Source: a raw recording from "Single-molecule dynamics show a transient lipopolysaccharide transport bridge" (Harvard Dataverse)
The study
The authors label one subunit at a time (LptA, B, C, D or E) of the machine that carries LPS from the inner to the outer bacterial membrane, and follow single molecules by TIRF, which lights only the side of each cell next to the coverslip. Bacteria are inferred to be live Escherichia coli.

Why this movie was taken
It is one of several uninduced controls (no arabinose) in cells carrying arabinose-inducible LptC(G153R), a mutant with disrupted binding to LptA; matching movies are of induced cells. Yellow to white: labelled LptB, the cytoplasmic ATPase of the inner-membrane complex (tag and exact dye unknown). Blue: cell bodies from one inverted phase-contrast still taken about 23 s earlier and repeated in every frame, so it cannot change and may be offset. No stimulus during the movie. 150 frames, 0.10 s apart, 0 to 15.2 s, the start of a 51 s recording. Spot-rich 30.7 µm crop, 0.080 µm per pixel; smoothed, static background subtracted, fixed contrast with the brightest objects saturated, no bleach or drift correction. Spots can also vanish by bleaching, blinking or leaving the lit zone; some may be dye stuck to the glass.

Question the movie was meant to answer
How do single LptB molecules behave over time in cells where the mutant LptC is not induced, for comparison with induced cells?

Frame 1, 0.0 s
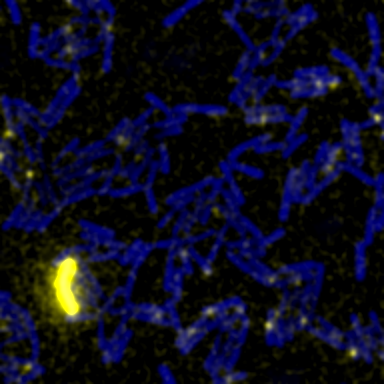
These E. coli cells carry the Lpt machine, which moves newly made LPS to the cell surface. From other work, a pair of LptB ATPases on the cytoplasmic face powers LptF and LptG, which pull LPS out of the inner membrane and pass it to LptC. LptA then bridges the periplasm to LptD and LptE in the outer membrane. A complex joined through that bridge should be held nearly in place, whereas an unbridged one should drift within the inner membrane, so LptB's motion can report whether its complex is connected. Mutant LptC(G153R) binds LptA poorly. Here it is uninduced, so bridging presumably relies on normal LptC, apart from any promoter leak.

At the start, labelled LptB is sparse: many rods in these crowded groups show no distinct spot, while others carry one or a few points or a faint haze, which could be moving or out-of-focus molecules. That reflects labelling and the thin lit zone, not how much LptB the cells hold. One whole rod is saturated, probably a damaged cell full of dye or an abnormally labelled one, and it cannot report single molecules. One frame cannot separate held from drifting LptB; persistence and displacement will.

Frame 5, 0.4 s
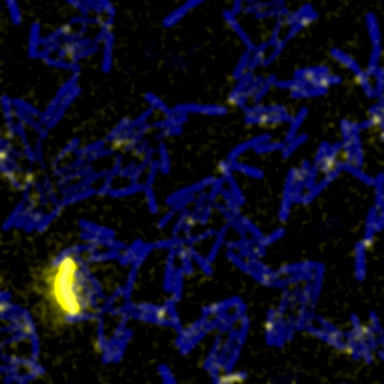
LptB is already showing two kinds of behaviour. In a few cells a molecule stays put: one in a short bundle of rods, and another at the edge of a cell cluster beyond the chains, hold to within roughly 0.1 to 0.2 µm in all five frames. A freely drifting inner-membrane complex would probably cover about 0.4 µm in this time, so these are candidates for LptB tethered through the LptC-LptA bridge. However, 0.4 s is short, and slow diffusion or stuck dye would look similar.

Elsewhere, LptB signals turn over within a few frames. One spot in a rod cluster is bright at 0.1 s, fades and is gone by 0.4 s, while others appear at cell ends or edges only by 0.3 to 0.4 s. These may be mobile complexes crossing the lit membrane, but blinking or bleaching could also explain them, and no clear path links the losses to the arrivals. Both kinds could coexist if bridges are only partly occupied even without induced mutant LptC.

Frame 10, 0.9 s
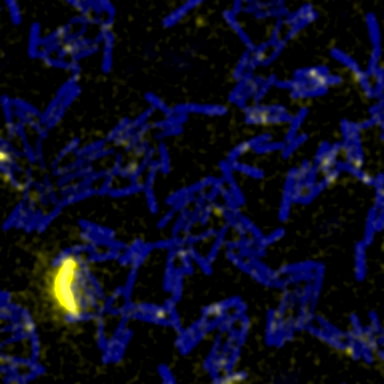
Most LptB signals keep turning over, while a few stay in one neighbourhood for the whole half second. In the short bundle of rods, LptB keeps within about 0.1 µm throughout, although it dims at 0.7 s, so the earlier hold stands: a bridged complex would fit, and so would stuck dye. In the pair of rods beside the saturated cell, LptB shifts about 0.4 µm and is back near its starting place by 0.8 to 0.9 s, as confined motion, slow diffusion or two alternately visible molecules might. LptB at the edge of the right-hand lower cluster, still until 0.4 s, creeps about 0.4 µm, whereas LptB in the splayed cluster beyond it stays within 0.1 to 0.2 µm.

Elsewhere, LptB on one rod disappears within a single frame, and new signals arise in the right-hand cell chain. One appears about 1.3 µm from its bright neighbour in 0.1 s, probably too far for one inner-membrane complex to travel. A stationary spot also appears off any visible cell at 0.7 s and dims by 0.9 s; it is probably glass-bound dye, so neither stillness nor sudden loss alone reveals LptB's bridging state.

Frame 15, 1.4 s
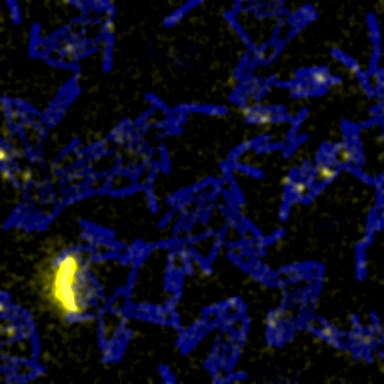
Some LptB molecules keep their place for most of this half second, as a bridged complex would, while others leave or arrive within a frame or two. In a short bundle of rods, LptB stays within about 0.1 to 0.2 µm in all six frames. In a separate cell group, LptB appears at 1.1 s and holds to 1.4 s. In the right-hand cell chain, several changing signals give way to two that persist from 1.2 s, wandering by roughly 0.3 to 0.5 µm, which could be slow confinement or free drift.

LptB at the edge of a splayed cell cluster is bright at 1.1 s and gone at 1.2 s, without leaving a path. In another rod, LptB dims and spreads over 0.2 s before vanishing, perhaps by moving or leaving the lit membrane. The presumed glass-bound dye also vanishes, between 1.0 and 1.1 s, probably by bleaching or blinking. Visible lifetime is therefore a poor measure of how long a bridge lasts.

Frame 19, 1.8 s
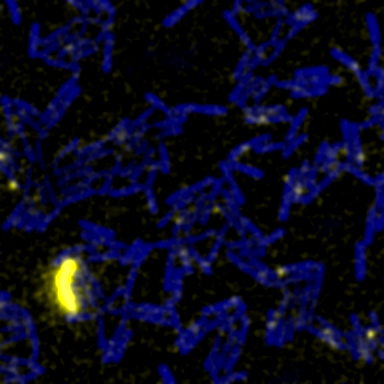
LptB in the short bundle of rods remains the best candidate for a bridged complex. It stays within about 0.1 to 0.2 µm again and only dims at 1.8 s, whereas a free inner-membrane complex would probably have wandered nearly 1 µm since the start. Two molecules taking turns at this site is still possible. In the central cell group, another LptB appears by 1.5 s and keeps its place to 1.8 s.

LptB elsewhere is less steady. In the splayed cluster, a dim signal holds until 1.6 s, lies about 0.5 µm away at 1.7 s and is bright by 1.8 s. One molecule could have moved and then paused, but a second arriving fits equally well. Of the two persistent signals in the right-hand chain, one stays to within roughly 0.3 µm while its neighbour fades by 1.7 s. In a compact cell group, LptB is bright at 1.4 s and gone at 1.5 s without a path, so bleaching or blinking could explain that loss without any bridge breaking.

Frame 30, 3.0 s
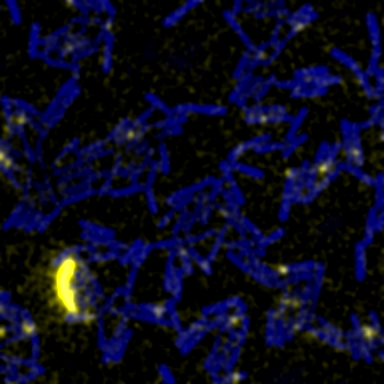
LptB keeps switching between staying put and vanishing, and one site now shows that loss of signal need not mean a bridge has broken. At the edge of the right-hand lower cluster, LptB is lost by 2.0 s, then a bright signal is back within about 0.2 to 0.3 µm at 3.0 s. A blinking, tethered molecule would do this, as would a second molecule reaching the same spot.

In the central group, LptB seen since 1.5 s holds within about 0.2 µm until 2.4 s, strengthening the case for bridging. A second appears about 1.7 µm away by 2.4 s, while the first is still visible, so it is a separate molecule. Both are gone by 3.0 s. In the splayed cluster, LptB wanders only 0.3 to 0.5 µm, dims at 2.8 s and returns.

LptB in the short bundle dims from 1.9 to 2.2 s and recovers, yet its centre stays within about 0.1 µm. It therefore remains a good candidate for a tethered complex, with haze from mobile neighbours in the same bundle probably adding to its flicker.

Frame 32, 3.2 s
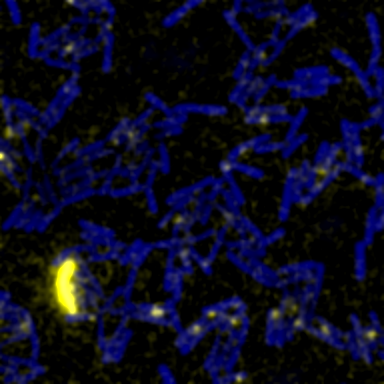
Over these 0.2 s, LptB again divides into molecules that stay local and signals that come and go. In a short bundle of rods, LptB keeps within about 0.1 µm in all three frames. In a pair of rods beside the saturated cell, a hazy signal sharpens and brightens within roughly 0.3 µm, as a molecule slowing down might, though a second arrival fits too. Both could be bridged complexes, but 0.2 s is too short to exclude slow drift.

LptB at the edge of the right-hand lower cluster shifts about 0.4 µm, dims and is gone at 3.2 s. That movement weakens, without excluding, the blinking, tethered molecule proposed at 3.0 s. Three points become distinct elsewhere in and beside this cluster at 3.2 s, at least 3 µm from the loss, so they are almost certainly other molecules. They probably entered the lit membrane, slowed into sharp focus or recovered from blinking; their arrival does not show bridges forming.

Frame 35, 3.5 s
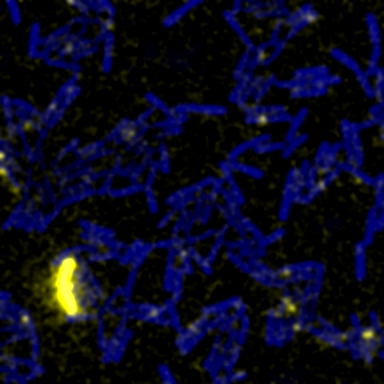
Some LptB keeps its place through this interval, as bridged complexes would, while other LptB drifts or fades. In the splayed cluster, LptB stays bright and within about 0.3 µm in all four frames; in the short bundle it dims at 3.4 s but recovers within 0.1 to 0.2 µm. Confinement by the LptC-LptA bridge fits both, though 0.3 s cannot exclude slow diffusion.

LptB in the lower-left cluster behaves differently: a hazy signal shifts about 0.6 µm over 0.3 s and sharpens by 3.4 s. That resembles an unbridged complex drifting through the inner membrane, though a second molecule could have replaced the first.

In the pair of rods beside the saturated cell, LptB is bright until 3.3 s, drops sharply at 3.4 s and nearly fades by 3.5 s, having shifted only 0.3 to 0.4 µm. Its sharpening at 3.2 s therefore did not begin a lasting bright hold. Bleaching, blinking or leaving the lit zone could explain the loss without any bridge breaking.

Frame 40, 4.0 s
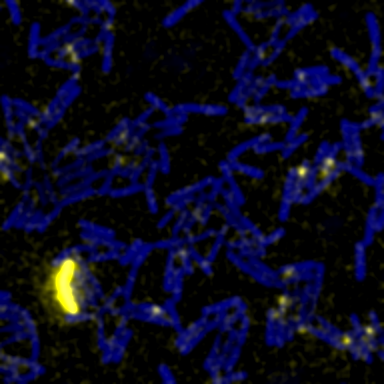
LptB shows holding, drifting and fresh arrivals side by side. In the short bundle, LptB stays within about 0.2 µm to 3.9 s, then dims and blurs at 4.0 s. In the splayed cluster, bright LptB persists but shifts by 0.3 to 0.5 µm at 4.0 s, while LptB in the adjoining rods, about 1.8 µm away, keeps its place from 3.6 s. Confinement by the LptC-LptA bridge fits best where displacement stays small, but slow diffusion or neighbouring molecules taking turns remain possible.

In the lower-left cluster, LptB that had sharpened holds only until 3.6 s, then shifts about 0.4 µm while fading and is gone by 3.9 s. This resembles a brief pause followed by drift, so sharpening alone does not mark a bridge.

In the right-hand chain, LptB becomes distinct at 3.8 s and another at 3.9 s, about 2.5 µm apart. Both remain at 4.0 s as separate molecules, too new to call bridged.

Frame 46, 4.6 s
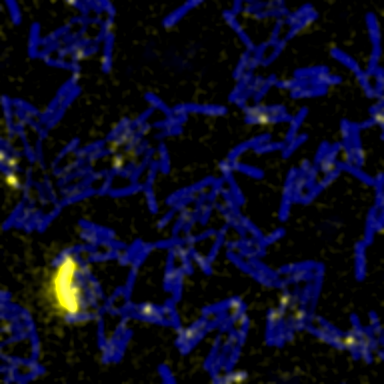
LptB shows its clearest contrast yet between holding and drifting. In the rods adjoining the splayed cluster, LptB keeps within about 0.3 to 0.4 µm through all seven frames, dipping only at 4.5 s. Having held since 3.6 s, it is now a strong candidate for a complex tethered by the LptC-LptA bridge, though stuck dye would also hold. Its neighbour in the splayed cluster dims and is lost by about 4.3 s. Three LptB signals in the right-hand lower cluster fluctuate in brightness but stay local, and one keeps within about 0.1 µm from 4.1 s, a tighter hold than any near it.

In the pair of rods beside the saturated cell, LptB dims and spreads from 4.1 to 4.3 s, then sharpens at 4.4 s and settles 0.6 to 0.9 µm from its start. A drifting complex slowing down would fit, as would replacement by a second molecule. The short bundle similarly turns from haze to a sharp spot by 4.5 s, without its centre moving.

In the right-hand chain, one LptB dims at 4.1 s and is gone by 4.2 s, so it was no lasting hold, while its neighbour wanders about 0.5 µm and dims. LptB at the left-hand cluster edge brightens suddenly at 4.6 s, too new to interpret.

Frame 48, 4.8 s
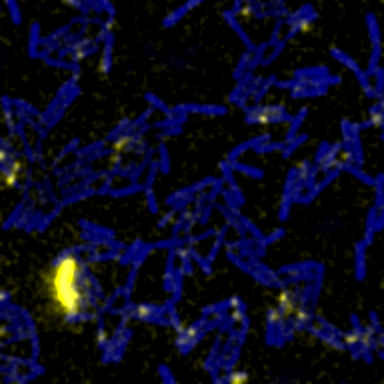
LptB at several sites is still held nearly in place, as bridged complexes would be, while other molecules drift or turn over. In the short bundle, LptB stays within about 0.1 µm and remains sharp. Three LptB signals in the right-hand lower cluster each keep within roughly 0.3 µm. At the left-hand cluster edge, the LptB that brightened at 4.6 s holds to 0.1 to 0.2 µm and stays almost as bright, yet its neighbour about 1.4 µm away shifts some 0.4 to 0.5 µm, so the whole cell has probably not moved.

In the pair of rods beside the saturated cell, LptB shifts about 0.4 µm in one direction over both steps. Its sharpening at 4.4 s was therefore not a firm arrest.

In the large cluster above the saturated cell, bright LptB is lost by 4.7 s and another signal strengthens about 1.5 µm away by 4.8 s, probably a different molecule because haze was already there at 4.6 s. LptB beside the splayed cluster keeps its place but dims and spreads at 4.8 s.

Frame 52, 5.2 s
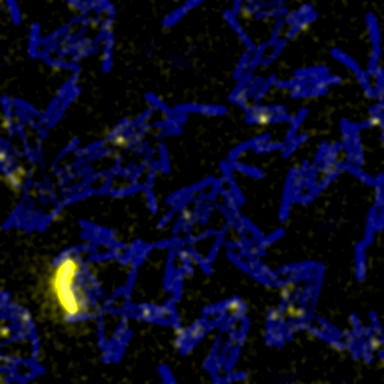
LptB in a few cells holds its place while LptB elsewhere appears to break loose or fade. In the short bundle, LptB stays within about 0.1 µm and sharp in all five frames, restoring it as a good candidate for a complex held by the LptC-LptA bridge, though stuck dye would do the same. In the right-hand chain, a hazy signal sharpens at 4.9 s and then keeps within 0.1 to 0.2 µm.

At the left-hand cluster edge, bright LptB instead spreads and dims over 0.4 s, its centre shifting about 0.5 µm. A complex becoming mobile would look like this, but so would bleaching beside a dim neighbour. In the right-hand lower cluster, two of the three held signals dim or blur at 5.1 s, while the third stays put.

LptB in the compact bundle to the upper right is distinct only at 5.0 and 5.1 s, so it was a brief stop or blink. Beside the saturated cell, LptB turns round and moves about 0.3 to 0.4 µm back the way it came, more slowly than it went. That reversal suits undirected wandering in the inner membrane better than release in one direction or a moving cell.

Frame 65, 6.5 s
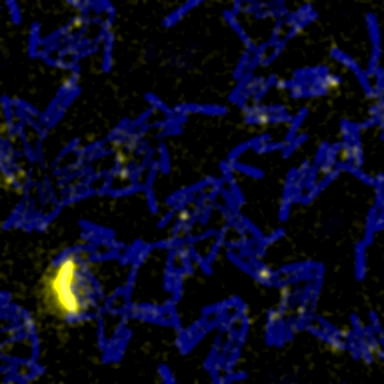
LptB in several cells keeps its place for around a second or more, as bridged complexes would, but many of these holds end here. In the short bundle, LptB stays within about 0.2 µm, despite blurring at 5.4 and 6.3 s. LptB in a rod at the far left, partly cut by the picture's border, had stayed bright at one place since 0 s, then vanishes within one frame at 6.1 s, with no shift seen along the border. One dye bleaching would look like this, so even a long hold can end with no bridge breaking. LptB in the middle group fades by 5.6 s and is sharp again within 0.2 µm at 6.3 and 6.5 s; a blinking, tethered molecule fits, as does a second molecule reaching that site.

In the lower-left cluster, LptB holds within roughly 0.3 µm to 6.1 s, lies about 0.5 µm away at 6.3 s and is nearly lost at 6.5 s. Release from a bridge would look like this, but so would drift after a pause. LptB beside the saturated cell keeps wandering, by about 0.7 µm, before it vanishes between 5.8 and 5.9 s, so it was mobile when lost.

At the end of the compact bundle to the upper right, faint LptB strengthens from 6.1 s and stays within about 0.3 µm, a new candidate for tethering.

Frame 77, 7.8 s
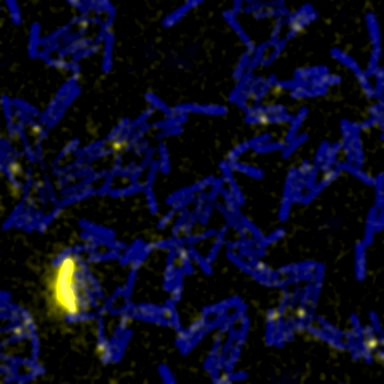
LptB in one cell shifts abruptly after holding, weakening the newest bridge candidate. At the end of the compact upper-right bundle, LptB moves about 1 µm along the cells between 6.5 and 6.8 s, drawn out into a streak on the way, then stays within about 0.4 µm until 7.5 s and is gone by 7.8 s. A complex that drifted and paused would do this, but light from both ends of the streak at 6.7 s means two neighbouring molecules are just as possible. Another LptB, visible with it from 6.8 s about 1.5 µm away, must be a separate molecule; it too is lost by 7.8 s.

In the short bundle, LptB returns within about 0.1 µm after dimming at 6.7 and 7.1 s. A bridged, blinking molecule fits, as does blinking stuck dye. In the large cluster above the saturated cell, LptB appears by 7.1 s and mostly holds to 7.8 s. A signal about 1 µm away had faded just before, but both places are lit at 7.4 s, so these are probably two molecules rather than one that moved and paused. In the middle group, LptB keeps within 0.3 µm until 7.3 s, then fades without a path, so bleaching could explain the loss.

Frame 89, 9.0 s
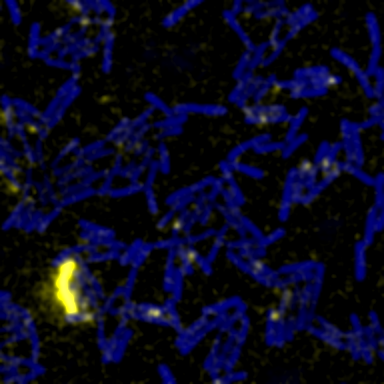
LptB still shows a few lasting holds amid rapid turnover. In the right-hand lower cluster, one LptB keeps within about 0.2 µm throughout these 1.2 s, a strong candidate for a complex held by the LptC-LptA bridge, though stuck dye would also hold. Its neighbour, about 2 µm away, fades, returns near the same place at 8.4 to 8.6 s and is lost by 8.8 s. A blinking, tethered molecule fits, as does a second arrival.

In the splayed rods below the central group, a dim LptB signal that had kept one place within about 0.1 µm since the start is lost at 8.7 s, and a signal lies some 0.7 µm away by 9.0 s. The held complex may have come loose, or it may have bleached as another arrived.

In the short bundle, LptB again keeps its place but spreads at 8.6 and 9.0 s, when mobile neighbours may contribute. LptB in the right-hand chain sharpens at 8.2 s and then wanders up to roughly 0.5 µm, so slow drift remains possible.

LptB in the large cluster fades from 8.2 s without a path. The saturated rod's lit area is by now about a quarter smaller than at the start, probably through bleaching, so such losses need not mean bridges are breaking.

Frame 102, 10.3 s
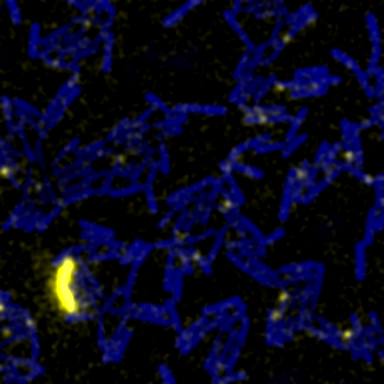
LptB settles into a new firm hold here. In the splayed rods below the central group, LptB wanders by up to 0.5 µm until 9.3 s, then stays within about 0.1 to 0.2 µm from 9.4 to 10.3 s and brightens. A drifting complex captured by the LptC-LptA bridge would look like this, though a second molecule arriving would too. In the right-hand lower cluster, the strong candidate still stays within about 0.2 µm, now for over 2 s. A neighbour less than 3 µm away shifts about 0.8 µm toward it between 9.9 and 10.1 s, blurring as it goes, so the whole group is not moving. Two faint signals about 1 µm apart had been visible there just before, so replacement is as likely as drift.

Elsewhere, LptB makes other new holds. In the central group it appears by 9.6 s and keeps within 0.1 to 0.2 µm to 10.3 s. In the right-hand chain, two molecules about 2.6 µm apart hold for most of a second; one is gone by 10.3 s. A spot nearby was already visible at 10.1 s, so it is a different molecule.

LptB in the pair of rods beside the saturated cell turns bright, hazy and bright in one place, then fades by 9.9 s: blinking, then probably bleaching.

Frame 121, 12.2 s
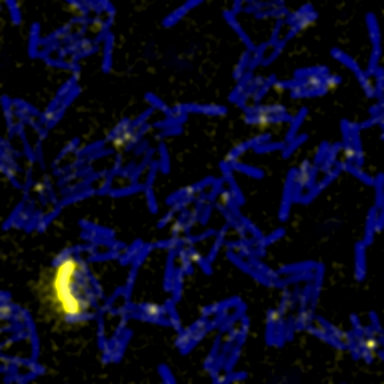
LptB at several sites stays put through all 1.9 s, as complexes held by the LptC-LptA bridge would. In the splayed rods below the central group, the LptB that settled at 9.4 s keeps within about 0.2 µm; in the right-hand lower cluster, another does so, flickering but no dimmer overall. Its neighbour creeps about 0.6 µm toward it in small steps until 11.2 s, then is gone by 11.6 s. That is a traceable path, as slow drift of an unbridged complex would give. At the left of the large cluster, LptB holds while its brightness fluctuates, which also fits blinking stuck dye.

In rods near the saturated cell, haze at 11.2 s becomes a sharp LptB spot that holds to 12.2 s, perhaps a complex being captured.

Toward the cell group's far end, LptB seems to jump 1.7 µm, but both sites are occupied at 11.2 s. These are therefore two molecules: one fades by 12.2 s, while the other, lost at 11.6 s, returns close to its place or is replaced.

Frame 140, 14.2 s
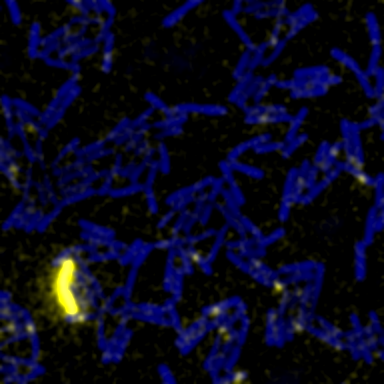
LptB's longest holds continue, while several newer ones end. In the splayed rods below the central group, LptB keeps within about 0.2 µm, now for nearly 5 s since it settled at 9.4 s, dimming and recovering as it goes. It is among the strongest candidates for a complex held by the LptC-LptA bridge, though blinking stuck dye would also fit. LptB in the short bundle keeps its place too, but dims.

In the rods near the saturated cell, LptB blurs at 12.5 s and is gone by 12.9 s, so my suggestion of capture at 12.2 s did not lead to a lasting hold. In the large cluster, LptB keeps within about 0.1 to 0.2 µm until 13.3 s, then fades by 13.9 s.

LptB in the lower-left cluster settles within 0.4 µm from 13.3 s. In the right-hand lower cluster, signals appear to move 1.3 µm out and 1.5 µm back in 0.3 s steps, probably too far for one inner-membrane complex, and both places are lit at 14.1 s, so different molecules taking turns is likelier.

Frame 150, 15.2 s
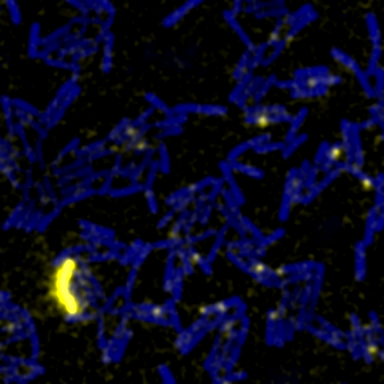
LptB finishes this stretch with long-lived holds alongside continued turnover. In the splayed rods below the central group, LptB keeps within about 0.2 µm, now for nearly 6 s, so it stays among the best candidates for a complex held by the LptC-LptA bridge, though stuck dye still fits. In the short bundle, the dimming at 14.2 s was not a final loss: LptB is bright again at 14.9 s within about 0.1 µm, by recovery or replacement.

In the right-hand chain, several LptB signals crowd together at 14.5 s and two stay bright at 15.2 s. One creeps about 0.5 µm from 14.7 s, more like slow drift than firm tethering. LptB in the rods near the saturated cell sharpens from haze by 15.0 s, too late to call captured.

Without induced LptC(G153R), then, some LptB appears confined and some mobile. Whether the mutant frees more of it needs complete tracks and the induced cells.

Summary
The Lpt machine carries new LPS to the outer membrane. From other work, LptB ATPases drive LptF and LptG, which pass LPS through LptC to the LptA bridge; LptB in a bridged complex should move little. Without induced LptC(G153R), visible LptB was mixed throughout.

In the short bundle, LptB occupied one position within about 0.1 to 0.2 µm from 0 to 15.2 s, dimming repeatedly, so blinking or replacement is possible. LptB in the right-hand lower cluster kept one place from about 4 s to the end, with an interruption near 13 s. In the splayed rods below the central group, a dim signal held from the start to 8.7 s, and a brighter one nearby settled at 9.4 s and held to 15.2 s. At the far left, LptB held until it vanished in one frame at 6.1 s, as a bleaching dye would. These could be bridged complexes. Stuck dye remains possible, but the third of the field clear of cells showed only one brief spot away from the picture's edge.

Other LptB moved: back and forth by 0.6 to 1 µm beside the saturated cell (4.4 to 5.8 s), and about 0.6 µm near the right-hand hold (10.3 to 11.2 s). Many signals vanished without a path, so their loss does not show bridge release. No shift in the balance of holding and drifting was evident.

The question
Partly. Without induction, some LptB stays within 0.1 to 0.3 µm for seconds, some drifts slowly, and many signals last only a few frames. The short bundle (0 to 15.2 s), right-hand lower cluster (from about 4 s) and splayed rods (9.4 to 15.2 s) best show holding; the pair of rods beside the saturated cell (4.4 to 5.8 s) and right-hand lower cluster (10.3 to 11.2 s) best show drifting. The mixture fits partly occupied bridges, but the movie does not show bridging itself: TonB, another inner-membrane protein, is confined to about 0.27 µm in radius (PMC5147803), so staying local need not mean a bridge. Blinking, bleaching, replacement, stuck dye and crowded cells prevent reliable fractions or lifetimes. It cannot show the mutant's effect. Two induced fields also contain holds lasting seconds, and the share of spots with a spot at the same place 1 s later overlaps (7 to 15% in three uninduced fields, 12 to 16% in two induced), without correction for crowding. Tracks from many cells are needed.

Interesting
1. LptB returns to the same places after dimming, notably in the short bundle. Long-lived bridges with blinking labels could do this, as could sites that repeatedly capture complexes. Moderate confidence in recurrence, low in its cause. Test with a second label on LptA or LptD, dye-only controls and fixed cells for blinking.

2. In the splayed rods, a long dim hold ends at 8.7 s, a signal wanders within about 1 µm of it, and a firm hold begins at 9.4 s. LptB could be switching from held to mobile and back, but separate molecules could explain it. Low confidence. Test with sparser labelling, faster frames and state-switching analysis, with LptA depleted.

3. Distinct LptB spots number about 14 to 17 per frame throughout, despite many losses, while the saturated rod loses about a quarter of its lit area, about half of that before 3.0 s. Mobile LptB may replenish the lit membrane, or dark dyes may recover. Moderate confidence in the steady count, low in its cause. Test with spot counts at several laser powers and photobleaching recovery.

